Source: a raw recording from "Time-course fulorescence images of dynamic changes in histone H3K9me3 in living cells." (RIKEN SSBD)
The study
The authors image histone H3 lysine 9 trimethylation (H3K9me3) in living cells with Hismet-HP1aCD, a FRET probe in which full-length histone H3 is linked to the HP1-alpha chromodomain, between CFP and YFP. The deposit includes FRAP recordings of probe mobility and two pseudocolour time-lapses, one of the probe and one of its H3K9R mutant.

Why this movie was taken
It is the mutant counterpart of the unmutated-probe time-lapse. Living COS-7 cells (African green monkey kidney line) express the probe with lysine 9 of its own H3 replaced by arginine, removing the site that it reads. A field of nuclei was filmed to follow mitosis; no treatment is recorded. Single panel, 73 frames, 5 min apart, 0 to 6 h by the archive's interval; no clock is printed. These are the authors' pseudocolour images, without raw channels or colour bar. Hue is inferred to be the CFP/YFP emission ratio (480/535 nm; blue low, through green and yellow, to red and pink high) and brightness probe fluorescence; colours are not separate stains. Single-pixel speckle is noise, and hues cannot be compared between movies. Scale is uncertain. Images were enlarged 2x and dim signal brightened (gamma 0.75).

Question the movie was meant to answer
Does the colour (emission ratio) of the H3K9R mutant probe change as cells go through mitosis, and if so, when and how?

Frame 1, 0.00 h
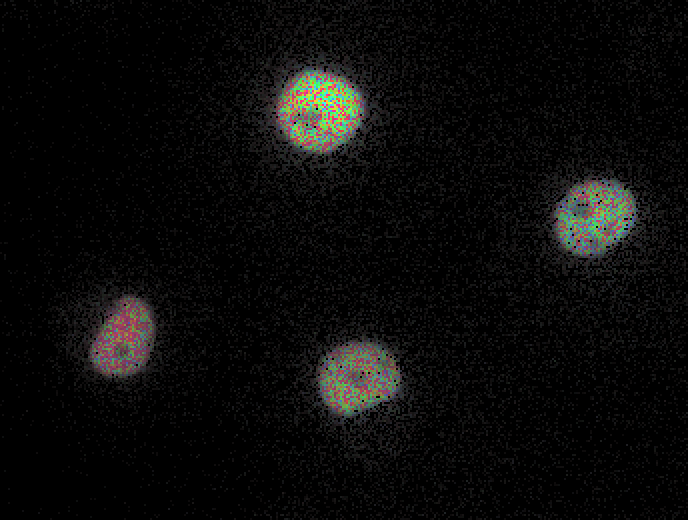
The probe in these COS-7 cells is a histone H3 fused to the HP1-alpha chromodomain between CFP and YFP, and H3 is normally assembled into nucleosomes. In the unmutated probe, trimethylation of lysine 9 gives the chromodomain a site on its own H3 tail, and binding there should change the distance or orientation of the fluorophores, and so FRET. Arginine at position 9 cannot be made into that mark, so a ratio change here would need another cause, such as chromatin compaction, FRET between neighbouring probes, or chromodomain binding to methylated endogenous H3. Mitosis tests this well: in other work, chromosomes condense and Aurora B phosphorylates H3 serine 10, which weakens HP1 binding to K9me3.

All four expressing cells appear to be in interphase: the probe fills smooth-edged, intact nuclei and is depleted from rounded areas, probably nucleoli, with no condensed chromosomes visible. Probe level differs between cells, highest in the nucleus enlarged here. Pixel-scale ratio scatter hides any fine pattern within nuclei, but the elongated nucleus averages a higher CFP/YFP ratio than the others. Because the mutant cannot report its own K9 methylation, that offset probably reflects expression, probe integrity or signal level, so each cell is best compared with its own interphase baseline.

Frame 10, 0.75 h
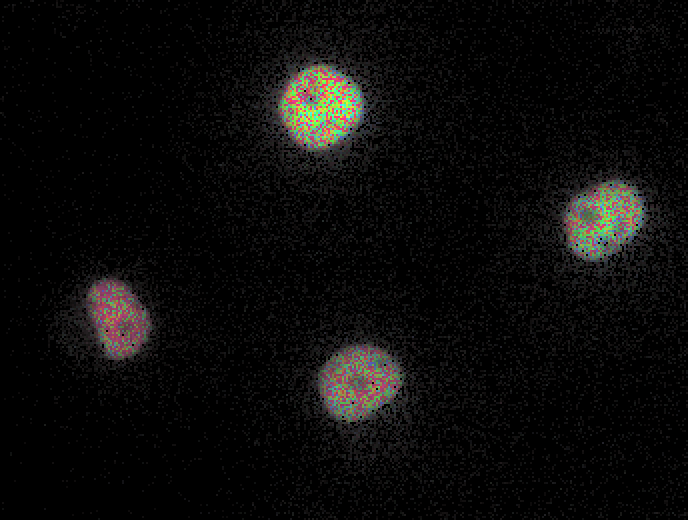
All four cells stay in interphase: every nucleus keeps a smooth edge and a probe-poor area, probably the nucleolus, and none shows condensed chromosomes or envelope breakdown. This stretch is therefore a pre-mitotic baseline. The elongated nucleus keeps its higher CFP/YFP ratio, so the offset is a lasting difference between cells. Any slight drift elsewhere, toward a higher ratio in the lower nucleus for instance, is hard to separate from frame-to-frame scatter and could equally come from YFP bleaching.

What does change is mechanical. The elongated nucleus turns steadily, its long axis passing through upright to lean the opposite way, and one flank becomes indented. In the brightest nucleus the nucleolus swings gradually around the centre, which suggests that it rotates too. In other cultured cells, microtubule motors and actin pull on nuclei through envelope linkers, probably the cause here. The turning and reshaping bring no clear ratio change, as expected if moving the nucleus leaves the probe's local conformation alone.

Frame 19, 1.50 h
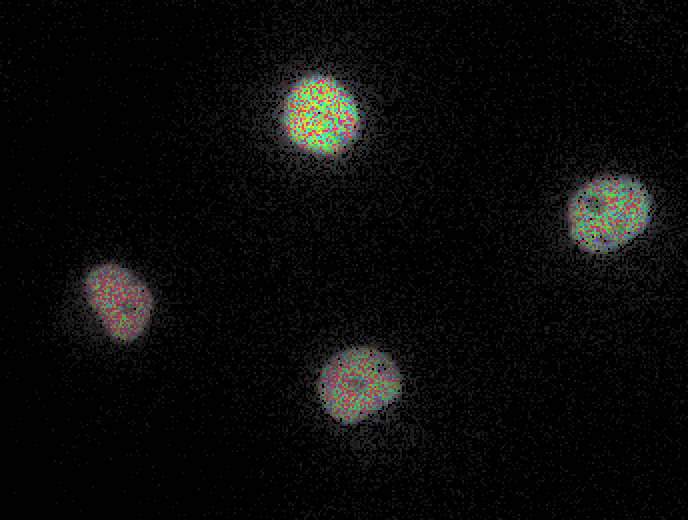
The brightest nucleus may be preparing for mitosis. Its probe-poor nucleolus keeps swinging round the nucleus, which supports the rotation inferred earlier, and fades as it goes: distinct at 1.17 h, weaker from 1.25 h, and only a faint trace further along the same path by 1.50 h. Over this interval the nucleus becomes about a tenth smaller, and its probe signal looks more uniform. In other cells, nucleoli disassemble in prophase as CDK1 shuts down rRNA transcription and chromatin begins to condense, so this is probably late G2 or early prophase. The nucleolus could instead be turning out of focus, but the other nuclei keep theirs, so a field-wide focus shift is unlikely. The edge stays smooth and no separate chromosomes are visible, so mitosis is not yet established.

The mutant probe's CFP/YFP ratio in this nucleus shows no change beyond its scatter. The other three cells remain in interphase, and the elongated one drifts and turns only a little further, still with its higher ratio.

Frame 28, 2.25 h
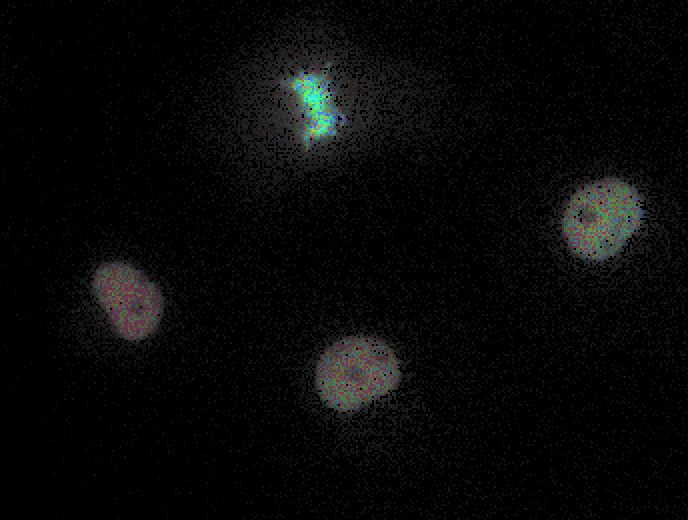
The brightest cell has entered mitosis, which supports the earlier late-G2/prophase reading. Its nucleus stays round and even through 1.83 h. At 1.92 h it is still rounded but slightly larger and mottled, as expected when chromosomes condense in late prophase. By 2.00 h it is replaced by clumped, irregular chromosomes amid a faint cytoplasmic haze, so the envelope has probably broken down and released unincorporated probe. The chromosomes then gather into a narrow, bent band with projecting arms by 2.25 h: late prometaphase approaching metaphase, probably through spindle-driven congression.

The H3K9R probe's CFP/YFP ratio starts to fall at 1.92 h, before the haze clearly rises, falls further by 2.00-2.08 h and stays low, which suggests more FRET. The three interphase nuclei show no matching fall; their dimming is probably display rescaling. Methylation of the probe's own K9 cannot explain the fall. Compaction may bring neighbouring probes together, or H3S10 phosphorylation, which weakens HP1 binding to K9-methylated H3 in other cells (PMC5852645), may free the chromodomain from endogenous K9me3. Dispersal of a soluble, higher-ratio pool fits the start less well, though it could deepen the fall once the envelope opens.

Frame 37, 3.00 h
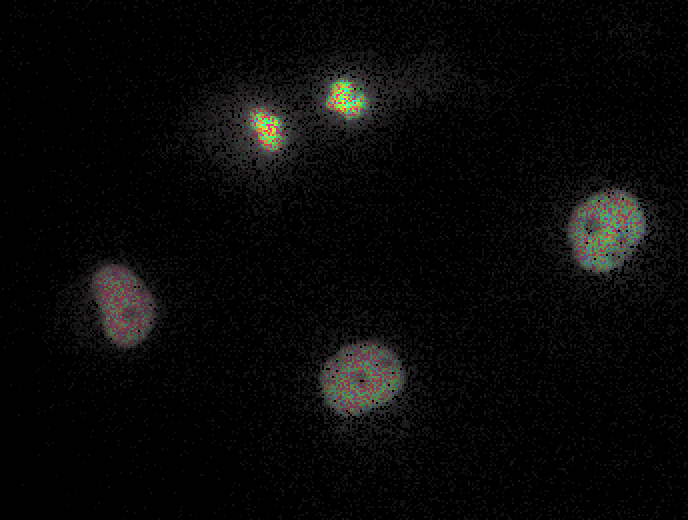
The cell completes metaphase and divides its chromosomes. They align as a straight plate at 2.33-2.50 h, split into two parallel sets by 2.67 h and lie far apart by 2.75 h, as expected when separase frees sister chromatids and the spindle pulls them poleward. The sets then move little and become rounder masses by 3.00 h, probably telophase. The probe haze divides around them, suggesting cytokinesis, although no cleavage furrow is resolved.

The H3K9R probe's CFP/YFP ratio stays low through 2.50 h, edges up around 2.58-2.67 h as the sisters separate, and climbs most clearly between 2.75 and 3.00 h, first in one daughter and then in the other, but not in the interphase neighbours. By 3.00 h both are close to the parent nucleus's own pre-mitotic level. The fall is therefore reversible and tied to mitosis. Because the ratio recovers while the two masses together cover only about half the parent nucleus's area, compaction alone fits poorly. Re-import of soluble probe also fits the start poorly, because the amount of probe on the chromatin has hardly risen by 3.00 h. In other cells, Repo-Man/PP1 begins removing H3S10 phosphate in anaphase (PMC3480639), so renewed chromodomain binding to endogenous K9me3 is plausible, though nothing here reports it.

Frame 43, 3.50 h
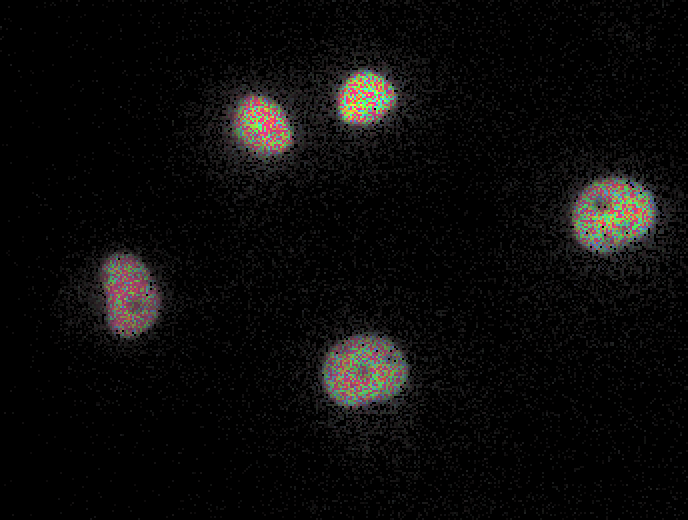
The two daughters are leaving mitosis and rebuilding interphase nuclei. Their compact, uneven chromatin masses swell steadily into smooth-edged ovals, roughly doubling in area by 3.50 h, as expected when chromatin decondenses inside a newly sealed envelope and nuclear import resumes. The broad cytoplasmic haze of probe around them fades to its pre-mitotic level by about 3.3 h while probe in the nuclei increases, although the interphase neighbours look brighter too (probably display rescaling). Re-import of soluble probe is therefore likely. Neither daughter shows a clear nucleolus yet.

The H3K9R probe's CFP/YFP ratio now separates the daughters. The rounder one stays near the parent nucleus's pre-mitotic level, with at most a slight rise within scatter. The other keeps rising and by 3.33-3.42 h stands clearly above that level. The neighbours change little beyond scatter. Because the return to the pre-mitotic level came before this swelling and refilling, neither decompaction nor re-import readily explains its start. Either could contribute to the one daughter's overshoot, but both nuclei swell and refill, so the difference between them remains unexplained.

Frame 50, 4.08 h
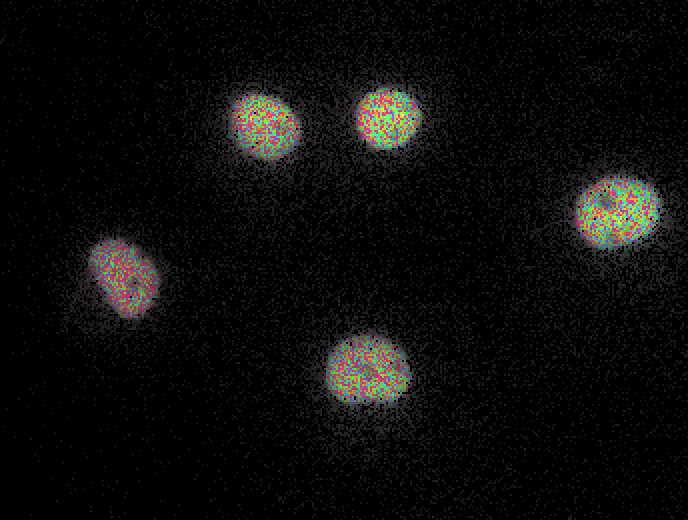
The daughters are now in early G1, and their nuclei keep growing, but more slowly. Each gains roughly a quarter to a third in area by 4.08 h, against the earlier doubling, and both remain smaller than the interphase neighbours. This fits continuing nuclear import and chromatin loosening. The larger daughter shows a faint probe-poor patch off-centre from about 3.83 h, possibly a re-forming nucleolus. The rounder one has a fainter dip near its edge that keeps roughly the same place across most frames from about 3.7 h, so it may be re-forming one too. The rounder nucleus also shifts and the pair draws slightly apart, probably as the daughter cells spread and migrate.

The H3K9R probe's CFP/YFP ratio shows no further sustained rise in either daughter, only frame-to-frame scatter. The recovery therefore came before this slower growth. A plateau while the nuclei still expand weakens ongoing decompaction as a major driver, but does not identify the cause, since chromodomain rebinding and return of soluble probe could both be largely complete. The three neighbours remain in interphase; the elongated nucleus tilts further and keeps its higher ratio.

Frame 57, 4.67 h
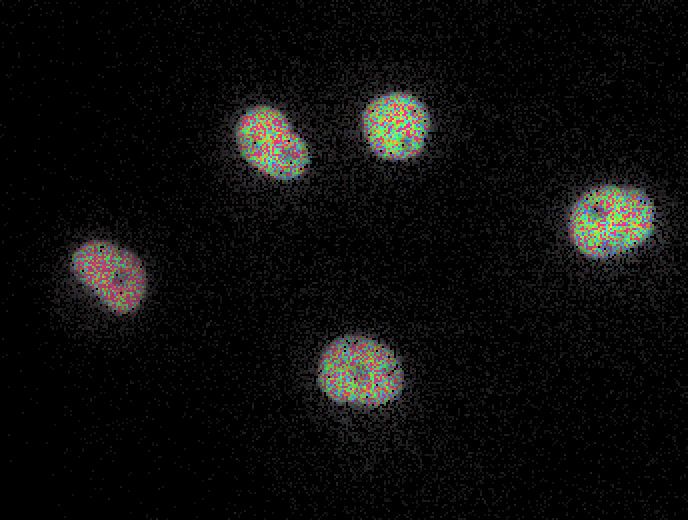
Both daughters are rebuilding the inside of their G1 nuclei. In the rounder one a probe-poor patch near the edge becomes distinct from about 4.17 h and stays in the same part of the nucleus, where a fainter dip was seen before. In its sister, the patch suspected earlier becomes clearer from about 4.33 h. Such persistence makes re-forming nucleoli the likely reading: in other cells, restarted rRNA transcription gathers nucleolar proteins at the rDNA and excludes most chromatin. The rounder nucleus gains a little over a tenth in area by 4.67 h. Its sister mainly changes shape, lengthening and then pinching at the waist by 4.67 h. Cytoskeletal forces on a soft young nucleus probably cause this; the intact, smooth edge argues against another division.

The H3K9R probe's CFP/YFP ratio settles very slightly lower in both daughters, close to scatter and partly shared by the elongated neighbour. The higher ratio in single frames such as 4.25 h is seen in neighbours too, so it is field-wide fluctuation. The plateau therefore broadly holds through nucleolar reassembly and reshaping, so neither seems to drive the mitotic ratio change. The neighbours remain in interphase, the elongated one still turning.

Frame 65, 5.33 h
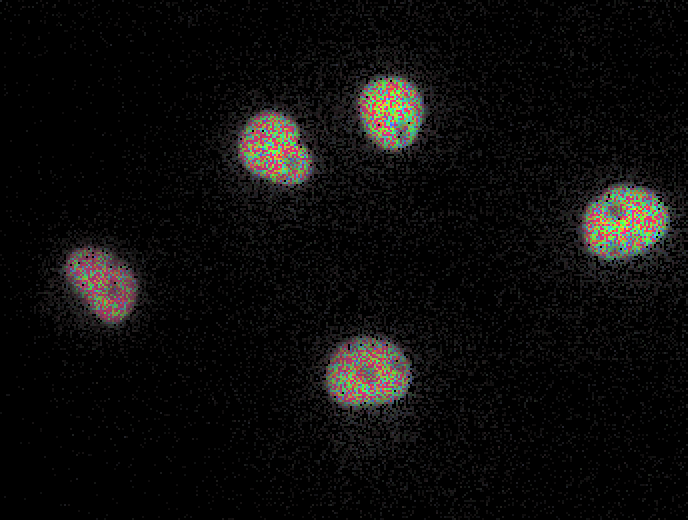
Both daughters remain in G1, and their nuclei are being reshaped rather than growing much further. The pinched nucleus has a notch in one flank that is clear at 4.75 h, shallower by 4.92-5.00 h and sharp again by 5.25-5.33 h. Its probable nucleolus stays in the smaller lobe. This reversibility, with no chromosome condensation, supports the earlier mechanical reading: probably cytoskeletal or centrosomal pressure on a soft, newly formed envelope. Its sister goes from round to egg-shaped by about 5.00 h, with its probe-poor patch toward the narrower end.

The H3K9R probe's CFP/YFP ratio shows no renewed mitosis-like fall in either daughter, and averages the same as in the previous interval. A small upward excursion at 5.33 h is shared by the interphase neighbours, so it is field-wide fluctuation and not a G1 chromatin change. The post-mitotic plateau holds through this deformation, so nuclear shape does not seem to set the ratio.

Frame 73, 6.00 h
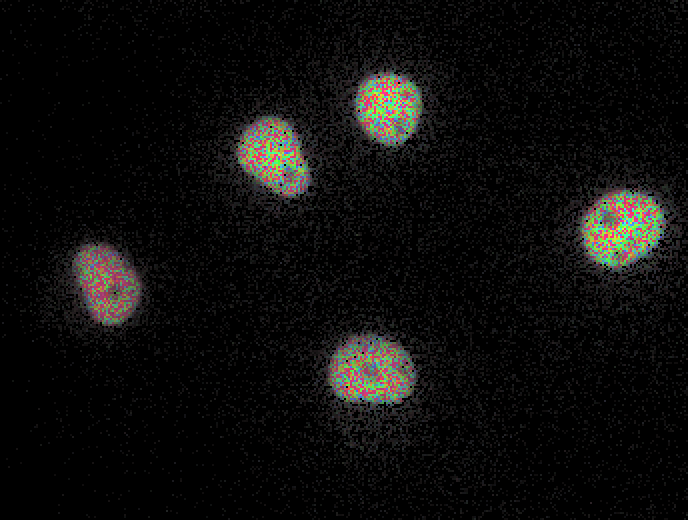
Both daughters stay in G1, with reshaping but no sign of another division. The pinched nucleus keeps its notch until about 5.8 h, then it shallows to leave a teardrop by 6.00 h, its probable nucleolus still in the narrower end. This second relaxation again fits transient cytoskeletal pressure. Its sister rounds slightly. The elongated neighbour swings back toward upright between 5.33 and 5.50 h as its waist fills out, then tilts slightly again, still with the highest ratio.

The H3K9R probe's CFP/YFP ratio shows no lasting change in daughters or neighbours, so steady YFP bleaching does not shape this record.

In the one division filmed, then, the mutant's ratio starts to fall in late prophase (1.92 h), stays low through metaphase, and climbs from anaphase to about its pre-mitotic level by 3.0 h, with one daughter overshooting by 3.4 h. Mitosis therefore affects this probe without methylation of its own K9. In the unmutated probe's time-lapse the ratio moves the other way, rising before envelope breakdown and dropping in anaphase, so the mutant does not simply reproduce that response. Nothing here reports which molecular change lowers the mutant's ratio.

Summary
The probe is histone H3 fused to the HP1-alpha chromodomain between CFP and YFP. Arginine at position 9 removes its own methylation site, so a FRET change must come from elsewhere: neighbouring probes, chromodomain binding to endogenous H3K9me3, or movement between soluble and chromatin pools.

One of four expressing COS-7 cells divided. Its nucleolus faded from about 1.25 to 1.50 h, probably late G2 or prophase. At 1.92 h the rounded nucleus was mottled, as in late prophase, and by 2.00 h condensed chromosomes lay amid a cytoplasmic probe haze, suggesting envelope breakdown. Chromosomes aligned by 2.33-2.50 h, separated by 2.67 h and formed compact telophase masses by 3.00 h. The daughter nuclei about doubled in area by 3.50 h as the haze faded, consistent with chromatin decondensation and probe import. Growth then slowed, and probe-poor patches, probably nucleoli, emerged faintly from about 3.7-3.8 h and became distinct after 4.17 h. Until 6.00 h the daughters stayed in G1 and mainly changed shape. The other three cells remained in interphase, the elongated one turning back and forth.

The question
Yes, in the one division filmed. Read as the CFP/YFP ratio, the mutant's colour is steady up to about 1.8 h, starts to fall in late prophase (1.92 h), falls further on condensed chromosomes by 2.00-2.08 h, stays low through metaphase (2.33-2.50 h), and begins rising as sisters separate (2.58-2.67 h). It climbs most clearly at 2.75-3.00 h, when both daughters are near the parent's own pre-mitotic level. One then overshoots by about 3.4 h; the other stays near that level. The interphase neighbours show no matching fall and recovery.

In the unmutated probe's time-lapse, two divisions followed throughout go the other way: the ratio jumps up before envelope breakdown, stays above its starting level through metaphase and drops in anaphase. The unmutated probe's rise therefore needs K9, whereas the mutant shows an oppositely directed mitotic change. The answer is partial: the timing is fairly clear, but it rests on one mutant cell, an inferred colour scale and noisy pixels. Sizes cannot be compared between the movies, and the cause is unresolved.

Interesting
1. Mutant and unmutated probe shift in opposite directions at nearly the same stages. A release of every chromodomain from K9me3 by H3S10 phosphorylation would lower both, so that idea would have to spare binding to the probe's own tail. Confidence: high for the opposite directions in these movies, low for the mechanism. Test: raw ratios from many cells, with Aurora B inhibition and a chromodomain mutant that cannot bind H3K9me3.

2. The mutant's fall starts before the cytoplasmic haze clearly rises, and its recovery is nearly complete while chromosomes are compact and before most soluble probe returns. This argues against compaction alone, and against probe release and re-import as the trigger. Confidence: moderate for timing, since frames are 5 min apart. Test: faster imaging with an envelope marker and an H3S10 phosphorylation reporter.

3. The elongated nucleus keeps a higher ratio than its neighbours throughout. It may differ in probe cleavage, expression, the soluble fraction or chromatin state. Confidence: high that the offset persists, low about its cause. Test: acceptor bleaching, ratio against expression across many cells, and H3K9me3 staining afterwards.

4. One daughter's G1 nucleus pinches by 4.67 h, relaxes, notches again by 5.33 h and relaxes by 6.00 h, with no clear ratio response. Transient cytoskeletal or centrosomal pressure on a soft new nucleus could explain it. Confidence: high for the reshaping, low for its cause. Test: image lamin, microtubules and centrosomes, then disrupt microtubules, actin or nuclear-envelope linkers.

